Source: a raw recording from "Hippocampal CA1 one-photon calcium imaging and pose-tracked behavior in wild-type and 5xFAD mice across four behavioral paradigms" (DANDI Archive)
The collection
201 sessions from 47 mice in three open-field versions and a contextual fear task, shared for asking how CA1 cells represent place, movement, objects and context across days, genotypes and treatments. This is one recording, not chosen for what it shows.
What is filmed: dorsal CA1 of a freely moving wild-type male mouse (H08, 6 months), day 2 of 4 in a 44 x 44 cm arena with four fixed objects; no drug is listed. One-photon miniscope through a GRIN lens; GCaMP6s brightens as calcium rises. Left: fluorescence. Right: dF/F above each pixel's 30th percentile, diffuse background removed, black 0 to white +9.9%; field-wide changes show only on the left. 59.43 s, starting 100 s into the session; 178 frames, 10 raw frames averaged each (about 0.34 s); 2.22 µm pixels. Authors' motion correction; no bleaching correction; lossy compression. One-photon images mix in out-of-focus light. Scored behaviour: mostly about 1 cm/s until 36 s, then faster (up to 10 cm/s); corner 13.9-37.5 and 44.6-45.9 s; object 4 in bouts 6.8-36.5 s, object 3 at 46.1, object 1 at 52.6, object 2 at 58.7 s; rearing 54.8-55.7 s.

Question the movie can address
Which spots in CA1 change in brightness, when, and does this relate to the mouse's movement, position or object visits?

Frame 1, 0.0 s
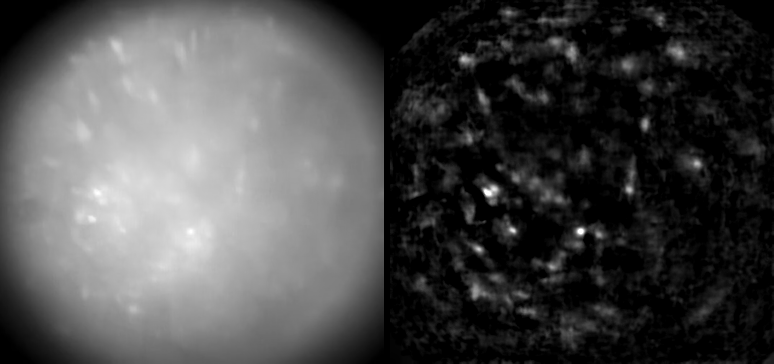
Dorsal CA1 holds a thin, tightly packed sheet of pyramidal neurons, seen here from above through the lens, among interneurons and a felt of dendrites and axons. Other work shows that CA3 and entorhinal inputs drive these neurons, local inhibition keeps most of them quiet, and many fire in bursts at particular places. Spikes open voltage-gated calcium channels, and GCaMP6s reports the calcium entry with a rise over a few hundred milliseconds and a decay of a second or more, so each spot summarises recent firing and single spikes are not resolved. The recording asks whether such cells follow the mouse's position, speed or visits to the four objects, in an arena it probably remembers from the day before.

At this moment the mouse is running along the wall, at about 7 cm/s over the first 2 s, with no object visit scored, and activity is sparse. A tight pair of spots and a few isolated ones, each about the size of a soma, stand above their own baselines, so a handful of cells are probably active or still clearing calcium from earlier firing. The weaker, blurred patches could be deeper cells or neuropil. The broad glow on the raw side is mostly out-of-focus fluorescence, and a bright spot there may simply be a cell with high resting fluorescence. One frame cannot tie any cell to behaviour.

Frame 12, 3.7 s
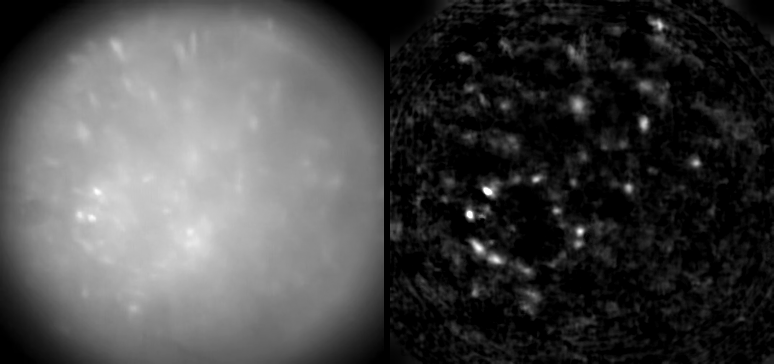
Activity passes from one small set of CA1 neurons to another, each on its own schedule, as the mouse slows along the wall from about 7 cm/s in the first 2 s to about 1 cm/s, with no object visit scored. One cell near the middle of the field brightens by 0.7 s, holds to about 2 s and then fades, as expected of a brief burst followed by calcium clearance. Another, near the upper edge, climbs to a peak at 1.7 s, while the mouse is still running, and fades afterwards. A cell on the left comes up by 2.0 s and stays bright, a neighbour below it strengthens over the same period, with another spot alongside it by 3.7 s, and a cell above and right of centre rises from 2.4 s. The tight pair noted at the start dims, then one bright spot there returns from 2.4 s, probably renewed firing.

The cell at lower centre stays lit, but it loses about two-fifths of its signal by 2.0 s and rises again by 2.7 s, so it has probably fired at least twice. The staggered timing argues against a shared motion or light artefact. The raw glow also falls by about 8% between 1 and 4 s as the mouse slows, so running, changing position or internally generated firing could all contribute to the turnover.

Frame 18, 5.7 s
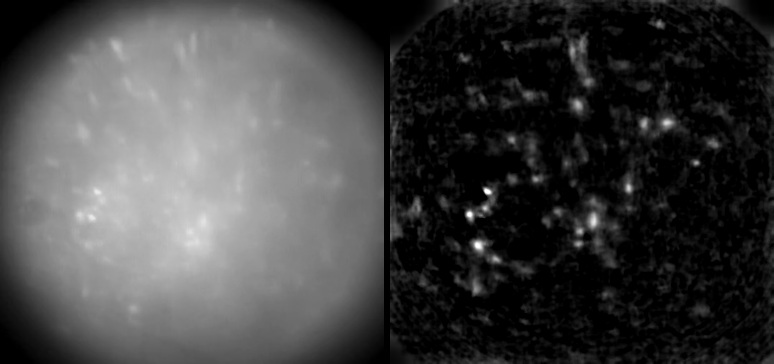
CA1 keeps replacing active cells while a few hold on, and the newest recruit is the clearest event. Beside two adjacent spots just below the field's centre, a cell is faint through 5.4 s and bright by 5.7 s, also showing in raw fluorescence. A rise within one frame suggests a fresh burst; its faint halo is probably scattered light or calcium in its processes.

Farther right, one cell rises steadily from 4.7 s as its neighbour dims. A lower-left cell fades until 5.4 s and rebounds at 5.7 s, so it has probably fired again. Near the top, elongated signals strengthen from about 4.7 s; these could be dendrites, or somata stretched by lens aberration. Two left-hand cells stay bright, implying continued spiking.

The mouse is still slow, and object 4 is not scored until 6.8 s. The late onsets could relate to its approach, but one coincidence cannot show that.

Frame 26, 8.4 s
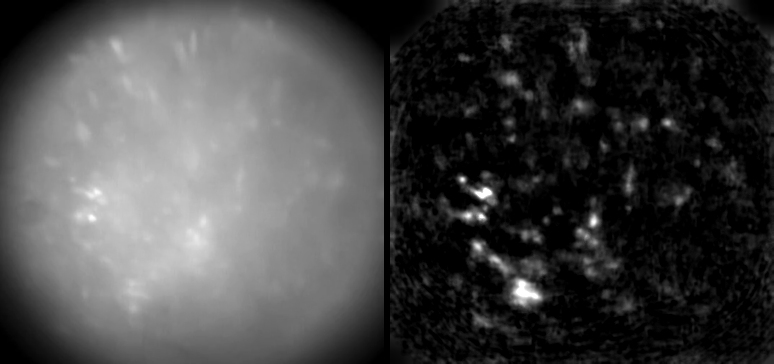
A local group of CA1 neurons on the lower left probably becomes active together, shifting activity away from the cell just below the field's centre. That cell stays bright to about 7.1 s and then fades gradually, as expected when firing slows and calcium is cleared. At 7.4 s a faint patch appears low on the left, and by 8.1 s it is a strong, multi-lobed signal that also shows in raw fluorescence. It probably combines several overlapping somata and nearby processes rather than one cell.

In the left-hand cluster, a second spot strengthens beside the lower cell from 7.1 s, and by 8.1 s the upper cell has broadened and another spot has appeared nearby. These near-simultaneous changes could reflect shared input, though a local focus shift could also contribute, since some spots change shape as well as brightness.

Object 4 exploration begins at 6.8 s, so the strongest recruitment follows it by about a second. Repeat visits are needed to test any link with the object.

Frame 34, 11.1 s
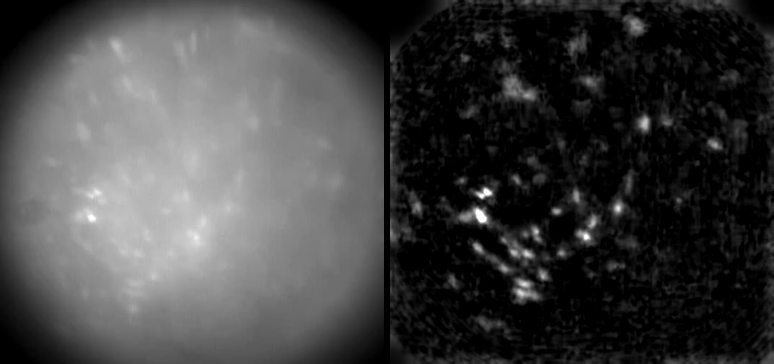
CA1 activity is spreading from the lower-left group to several separate cells, as that group's shared signal subsides. The multi-lobed patch stays strong to 8.7 s, then breaks by 9.4 s into narrower lobes that persist at about half their peak to 11.1 s. The group's firing has probably slowed, leaving calcium to clear. Nearby haze fades and small spots sharpen over the same step, so a slight focus change could contribute.

Later onsets are staggered, which fits separate bursts better. In the left-hand cluster, the lower cell is weak at 9.7 s, rises at 10.1 s and is intense by 10.7 s, also in raw fluorescence, while its upper neighbour stays bright, implying continued firing there. Right of centre, a cell first stands out at 10.7 s, and one farther up, already active at about 3 s, strengthens again by 11.1 s. Small spots also emerge between the left-hand cluster and the fading patch.

The mouse is still slow, by the wall and not yet scored in the corner, so corner entry cannot explain these onsets. The first object 4 bout ended at 8.1 s, so they do not coincide with a scored object visit either.

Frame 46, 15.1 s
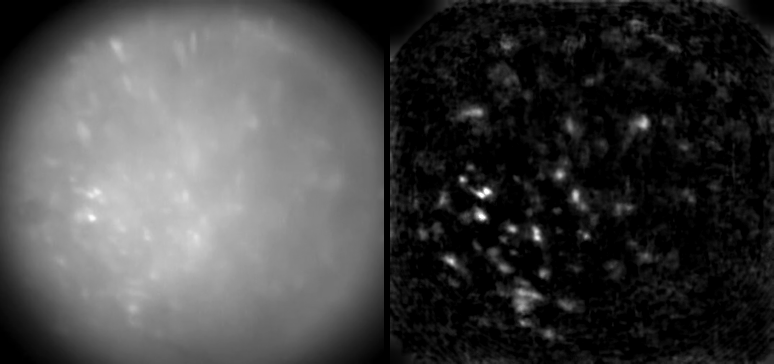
CA1 activity turns over again as the mouse visits object 4 and settles into the corner, with older transients fading while several cells begin at different times. Near the field's centre, a neuron weak at 11.1 s is intense by 11.8 s, stays bright to about 13.8 s and is clearly dimmer by 15.1 s. A plateau that long suggests repeated spiking, followed by calcium clearance. The cells just below it fade gradually over the same period.

The lower-left patch fades to about a third of its 8.4 s peak and recovers only slightly around 14 s, but a spot below it comes on at 13.1 s and others follow beside it, so activity there is passing to neighbouring cells. Between this patch and the centre, a cell that was already weakly active brightens again from 13.1 to 14.4 s. Two farther left come on together at 14.1 s; one of them is the cluster spot that appeared at 8.1 s. The left-hand cluster stays active throughout.

The second object 4 bout runs from 13.4 to 15.0 s and corner occupancy starts at 13.9 s, so the two leftmost onsets fit either. The returning cell came on late in the first bout as well, making it the best object 4 candidate so far, but two events are few, and other recruitment precedes both the bout and the corner.

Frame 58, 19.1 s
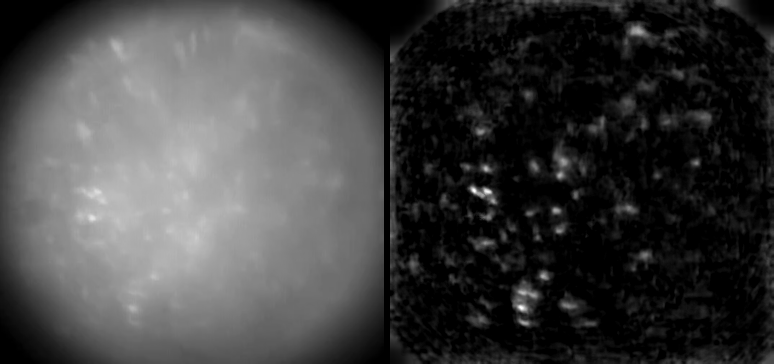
CA1 activity keeps changing while the mouse stays in the corner, so occupying that place does not hold a fixed set of cells active. Several cells bright at 15.1 s fade over the next two to three seconds, including one far left of the lower-left patch and the lower cell of the left-hand cluster, as expected when firing stops and calcium clears. That weakens a simple corner explanation for these late-onset cells. The object 4 bout ended at 15.0 s, so their fading would fit an object response as well as small changes in heading or posture.

New onsets are staggered. Just above the field's centre, a broad signal builds from 16.5 s, peaks at about 17.1-17.8 s and fades by 19.1 s; its soft halo suggests a deeper cell or active neuropil. A compact cell above the lower-left patch jumps at 17.1 s and then decays, fitting one burst. Two small cells below the centre follow, at 17.8 and 18.5 s. No object visit is scored in this interval, so none of these needs one.

The upper left-hand cell stays bright, implying continued spiking. The lower-left patch persists but its brightest part shifts downward, probably a change among overlapping cells, or slight refocusing.

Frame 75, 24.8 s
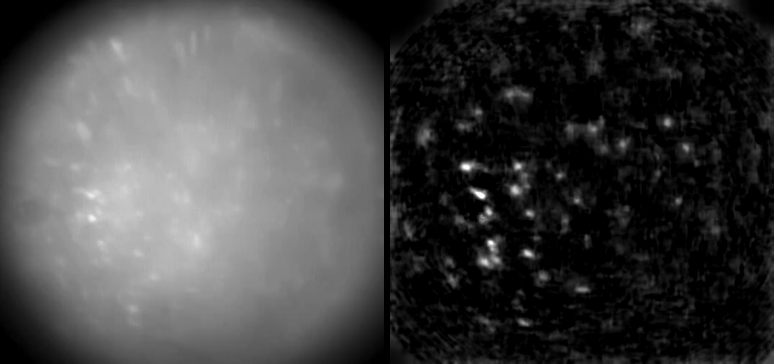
CA1 shifts its activity from the lower-left group toward the left-hand cluster and its surroundings while the mouse stays slow and in the corner. The lower-left patch dims after 20.1 s into narrow remnants that are nearly gone by 24.8 s, as expected if its cells stop firing and clear calcium. Just above the left-hand cluster, a weak cell is intense by 21.2 s and stays bright, implying repeated spiking; the cluster's persistent upper signal lasts too, but it narrows to a thin streak, so part of it has probably stopped firing.

By 22.2 s three well-separated cells have come on: one above the fading patch, one far left and one below centre, the last also clear in raw fluorescence. The first persists, but the other two fade, so similar onsets do not mean equal firing. The first two are already rising at 21.5-21.8 s, before the object 4 bout scored from 22.2 s, so contact cannot have started them. Shared input is possible; in other work, pauses include sharp-wave ripples that co-activate CA1 cells, but this frame rate cannot reveal ripples.

By 23.8 s, during that bout, a multi-lobed signal appears below the cluster, probably several overlapping cells, and by 24.8 s two spots strengthen to the cluster's right. The object 4 candidate from the first two bouts stays dark through this one, which weakens it. Corner occupancy alone still cannot explain the turnover.

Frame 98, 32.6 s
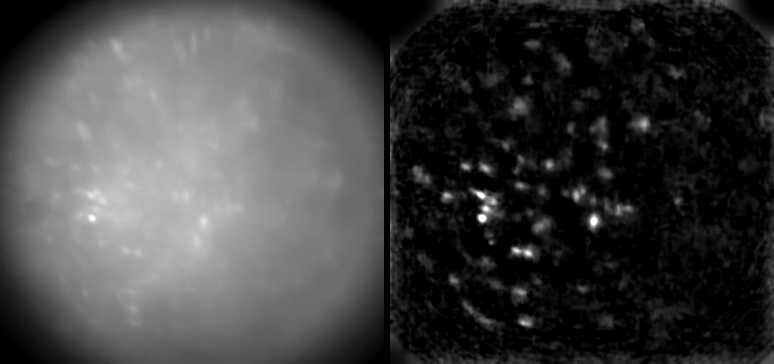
Neighbouring CA1 neurons in the left-hand cluster trade activity while the mouse stays slow and in the corner. The lower cell, weak at 24.8 s, is intense by 25.5 s and remains bright to 32.6 s, implying repeated spiking. The persistent upper cell fades almost to baseline by 31.2 s, then is bright again by 32.6 s, so it paused and probably resumed firing. The cell above the cluster declines after 28.9 s, as expected when firing slows and calcium clears.

Activity also spreads toward the centre, mostly through cells that have fired before. A close pair comes on from 25.2 s and then weakens; its right-hand member lies exactly where the central neuron was bright at 11.8 s. A cell to its right follows by 27.5 s, at the site first lit at 10.7 s. Below the pair, the cell recruited at 5.7 s returns by 31.2 s and strengthens, also in raw fluorescence. The multi-lobed group below the cluster subsides.

The lower cluster cell and these three sites were all active before corner entry and are active again inside the corner, so corner occupancy alone does not control them. The pair and the lower cell come on during the object 4 bout at 24.7-25.7 s, but the onsets at 27.5 and 31.2 s have no scored visit. Small posture changes or internally generated firing remain possible drivers.

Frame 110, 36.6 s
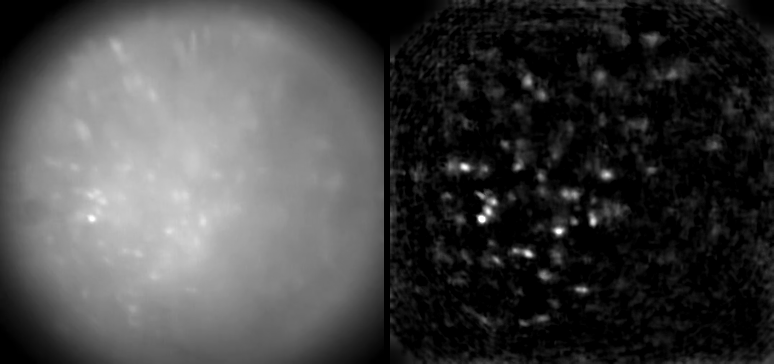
CA1 recruits a short-lived group between the left-hand cluster and the field's centre, while other cells begin more sustained firing. By 33.2 s three neighbouring spots form a diagonal chain. The one farthest from the centre is brightest first, the middle one strengthens by 34.6 s, and all are dim by 36.6 s. This could reflect brief, overlapping bursts, but the sampling is too coarse to establish a firing sequence.

A cell above and right of centre rises over the same period, and another above the cluster strengthens by 34.6 s; both remain clear, suggesting repeated spiking. Below centre, the compact cell fades from 34.6 s as its left-hand neighbour becomes intense by 35.3 s, so activity shifts between adjacent cells. In the cluster, the lower cell stays bright while the upper one declines and two spots between them strengthen, at 34.9 and 36.3 s.

Almost all of these onsets precede the speed increase at about 36 s, so faster running cannot have caused them. The chain and the two sustained cells also begin before the last object 4 bout (34.8-36.5 s), so contact did not start them either; only the neighbour below centre and the cluster spots brighten within it. No obvious new recruitment accompanies the first half-second of faster movement.

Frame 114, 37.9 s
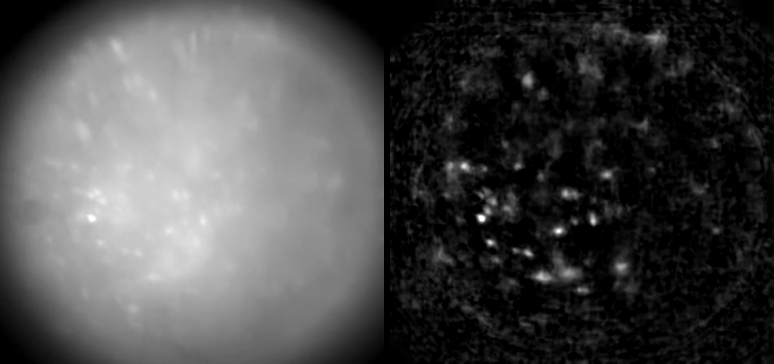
CA1 recruits new cells as the mouse speeds up and leaves the corner. Just below the left-hand cluster, a compact cell is dim at 36.6 s, bright by 36.9 s and weaker by 37.9 s, fitting a short burst followed by clearance. Toward the lower edge of the active region, a broad signal with two lobes appears at 37.6 s and strengthens by 37.9 s, as does a separate spot to its right. Their soft outlines suggest deeper or overlapping cells, or active neuropil.

The compact cell fires before the corner exit at 37.5 s, while the later signals coincide with it, so speed, changing position or both could contribute. The raw glow also rises across the whole field; this could be neuropil activity driven by running, although tissue movement or blood-flow changes could do the same.

The lower cell of the cluster is still bright 0.4 s after the exit, but most transients here take 2-5 s to halve, so this may be calcium left from firing inside the corner. Cells above the cluster and right of centre dim gradually, though background subtraction may exaggerate this.

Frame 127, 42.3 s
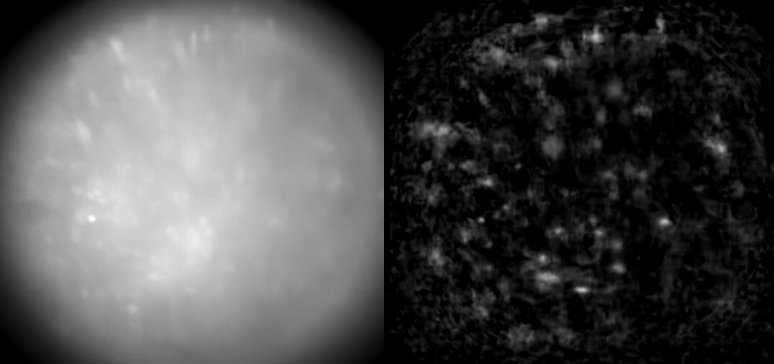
CA1 loses much of the set of cells active in the corner and becomes quieter as the mouse moves along the wall. The lower cell of the left-hand cluster and several compact cells below it and toward the centre dim progressively from about 38.6 s, and most are weak by 41.0 s, as expected if firing slows and calcium clears. By 42.3 s fewer cells stand out strongly than at any earlier time. The cluster cell was also active before corner entry, which still argues against a purely corner-bound cell.

Weaker signals begin at different times: a broad patch low on the far left by 39.3 s, others above the cluster and centre by 40.3 s, and a compact cell on the right by 41.0 s, which also shows in raw fluorescence by 42.3 s. The right-hand cell is the best candidate for position-related firing, but needs a repeat pass. The softer patches may be deeper cells or neuropil; a slight focus shift or stronger background subtraction as the raw glow rises could exaggerate the switch.

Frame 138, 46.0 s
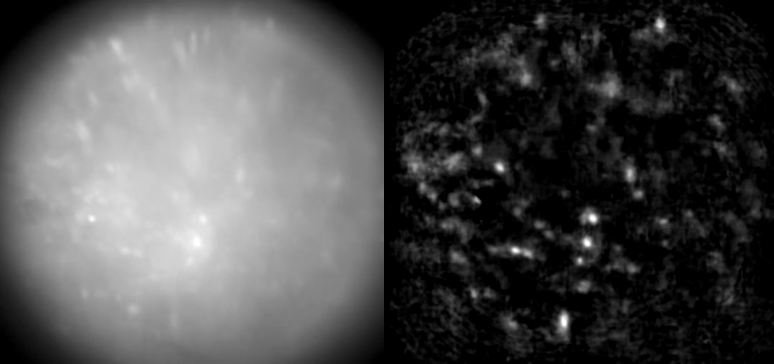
CA1 activity concentrates in a row of neurons just below the field's centre as the mouse passes through a corner. The lowest is bright by 43.6 s, its upper neighbour strengthens at 44.7 s and outshines it by 45.3 s, and the next cell up joins by 45.7-46.0 s as the first fades. The upper two also stand out in raw fluorescence, so these are probably overlapping bursts in separate cells. The top signal lies at or beside the cell that fired at 5.7 and 31.2 s, so this order need not be a place sequence, and one pass could not show one.

The first cell precedes corner entry at 44.6 s. By 46.0 s, a cell beside the left-hand cluster and an elongated signal left of the row have joined. A compact cell near the lower edge goes from faint to one of the strongest rises in the movie between 45.3 and 46.0 s, just before the scored object 3 visit at 46.1 s; approach or corner exit could contribute.

The right-hand place-cell candidate is fading by 44.3 s. Thin, edge-like signals in the left-hand cluster at 43.6 s may reflect a small tissue shift around a bright resting cell, although one outlasts the step by about three seconds and could be a cell.

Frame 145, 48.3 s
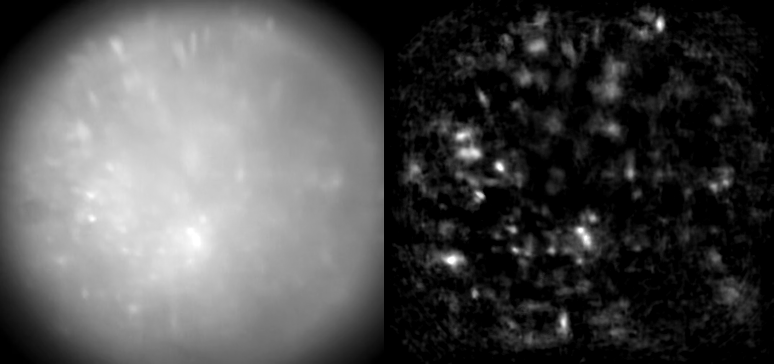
CA1 shifts from the row near the centre toward its left side after the mouse leaves the corner, makes the scored object 3 visit and crosses the arena centre. In the row, the upper cell dims after 46.3 s, consistent with less firing and calcium clearance. Its lower neighbour stays active, and a spot touching it strengthens by 48.3 s, probably an overlapping cell. The elongated signal to the left and the spot near the lower edge also fade.

A lower-left cell, weak at 47.0 s, is bright by 47.7 s and stays so; it was last strong at about 15 s, during the second object 4 bout. Above the left-hand cluster, two soft signals emerge by 47.7 s and are strong by 48.3 s, when a cluster cell also brightens in raw fluorescence, suggesting a fresh burst. A slight focus shift could contribute to the soft pair, since they replace a faint diagonal band.

These onsets come about half a second or more after the brief object 3 visit ends at 46.9 s, with the mouse in the centre zone, so changing position is at least as plausible a driver. The cell beside the cluster stays bright throughout, implying repeated firing not tied to the visit.

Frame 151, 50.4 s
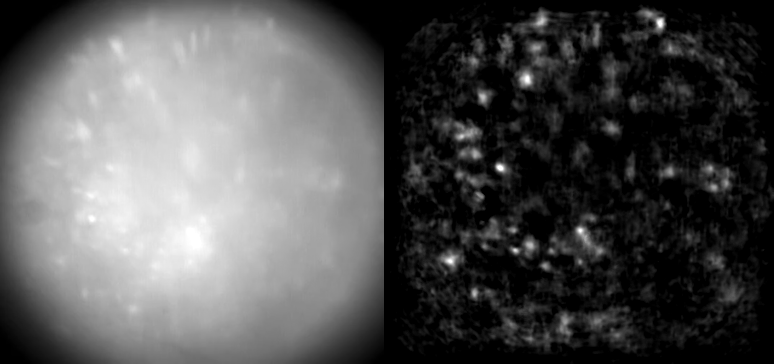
CA1 brings back a neuron well above the left-hand cluster while most cells that came on after the object 3 visit begin to fade. The returning cell rises at 49.0 s, is bright by 49.4 s and is still bright at 50.4 s, so it probably fires repeatedly rather than in a single burst. The soft pair above the cluster dims by roughly a quarter and the cluster cell weakens over about two seconds, as expected if firing slows and calcium clears, whereas the lower-left cell dips only briefly. In the row below centre, the lower cell fades more than its upper neighbour, and a compact cell to their left strengthens by 50.4 s.

The cell beside the cluster stays bright, now for over four seconds, extending its sustained firing. The cell above the cluster comes on in the centre zone at about 6 cm/s, between object visits, but the same site was lit more weakly at 27.9 and 34.6 s, with the mouse slow and in the corner. Neither running nor one fixed position can therefore fully explain it. Streaky texture from 49.7 s suggests tissue movement, so fainter changes, including the spots emerging on the right, are uncertain.

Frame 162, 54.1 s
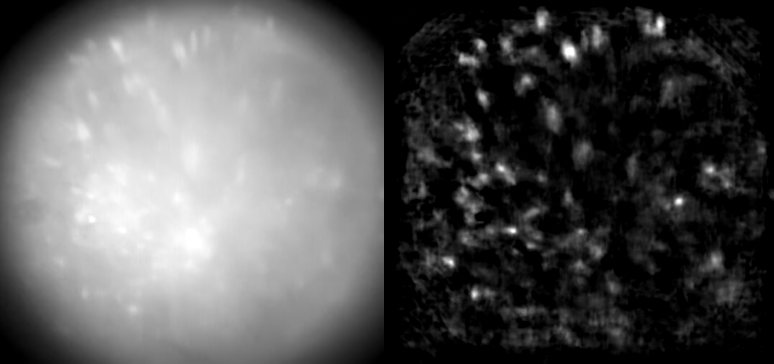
CA1 recruits several neurons in turn around the object 1 visit, while the row below centre falls quiet. Between that row and the left-hand cluster, a cell moderately lit since about 47.7 s jumps to intense by 51.7 s and then fades slowly, fitting a new burst followed by calcium clearance. A smaller cell nearer the centre appears by 52.4 s. Both precede the scored visit at 52.6 s, so approach, position or running at about 10 cm/s could drive them, but the visit itself cannot.

On the right, a compact cell is weak from about 52.0 s and bright by 53.7 s, also in raw fluorescence. Its strong rise falls within the object 1 visit, which lasts until 55.3 s, but its weak start comes earlier, and without a repeat visit it cannot be called object-related. Near the top, a cell builds gradually from 51.7 s and is intense by 54.1 s, while a softer, elongated signal below it grows. Several resting-bright spots there strengthen together with the raw glow, which nears its peak, so field-wide brightening or refocusing probably adds to these.

The cell beside the cluster dims by 52.4 s and rebounds by 53.4 s with a neighbour, so its sustained firing probably paused and resumed.

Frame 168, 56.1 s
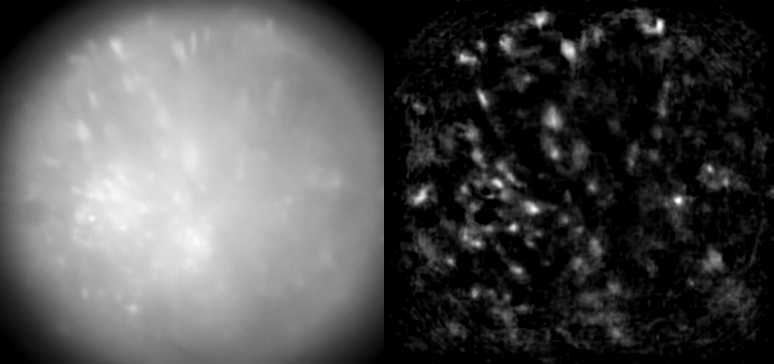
CA1 strengthens a small, scattered group of neurons around the scored rear at 54.8-55.7 s. Between the left-hand cluster and the field's centre, a soft signal that has been building since 53.7 s becomes a compact bright cell by 55.1 s and stays so to 56.1 s, as expected of a burst with slow clearance or continued spiking. A cell below it, faint at 54.7 s, strengthens over the same step. Far left, a cell that was moderately active at 52.4-53.1 s rises again from 54.7 s and is intense by 55.4 s. Meanwhile two lower-left cells dim, so this is a change of active cells rather than a general rise.

Rearing changes posture, head direction and sensory view, any of which could contribute, as could position. The rear also begins while the mouse is still scored at object 1, until 55.3 s, so the two cannot be separated, and the first cell's slow build starts before the rear. Head movement may have shifted focus slightly, though the compact new spots favour local firing.

The right-hand cell that came on around object 1 remains bright through the rear with no measurable decline, suggesting repeated spiking.

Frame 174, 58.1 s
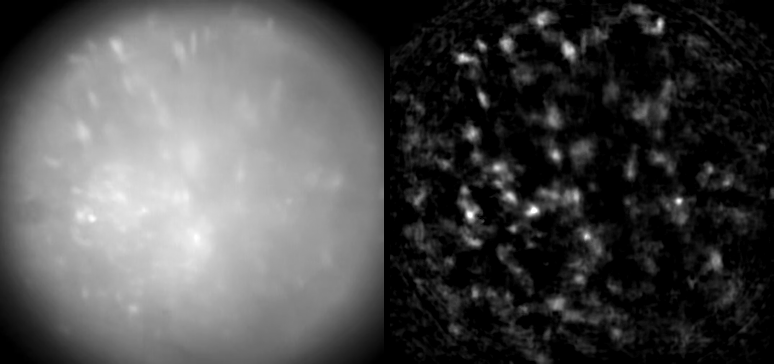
A CA1 cell between the left-hand cluster and the field's centre probably keeps firing after the rear, and activity then spreads to its surroundings. This cell, which became bright during the rear, strengthens to a peak at about 56.7-57.1 s, too late for clearance from the earlier burst alone, then declines. Its neighbour toward the cluster brightens by 56.7 s, peaks near 57.1 s and weakens. On the other side, a faint haze at 57.1 s grows into a multi-lobed band by 58.1 s, probably several overlapping or deeper cells, or neuropil.

Meanwhile the far-left cell and a lower-left cell recruited around the rear fade, so their activity is more transient. At 58.1 s a compact cell in the row below centre stands out, also in raw fluorescence, and a cluster cell brightens too, though a small tissue shift may contribute there. These onsets precede the scored object 2 visit at 58.7 s; approach or position could drive them, but contact cannot. The right-hand cell stays lit for more than two seconds after the object 1 visit ends, extending its probable sustained firing beyond both the visit and the rear.

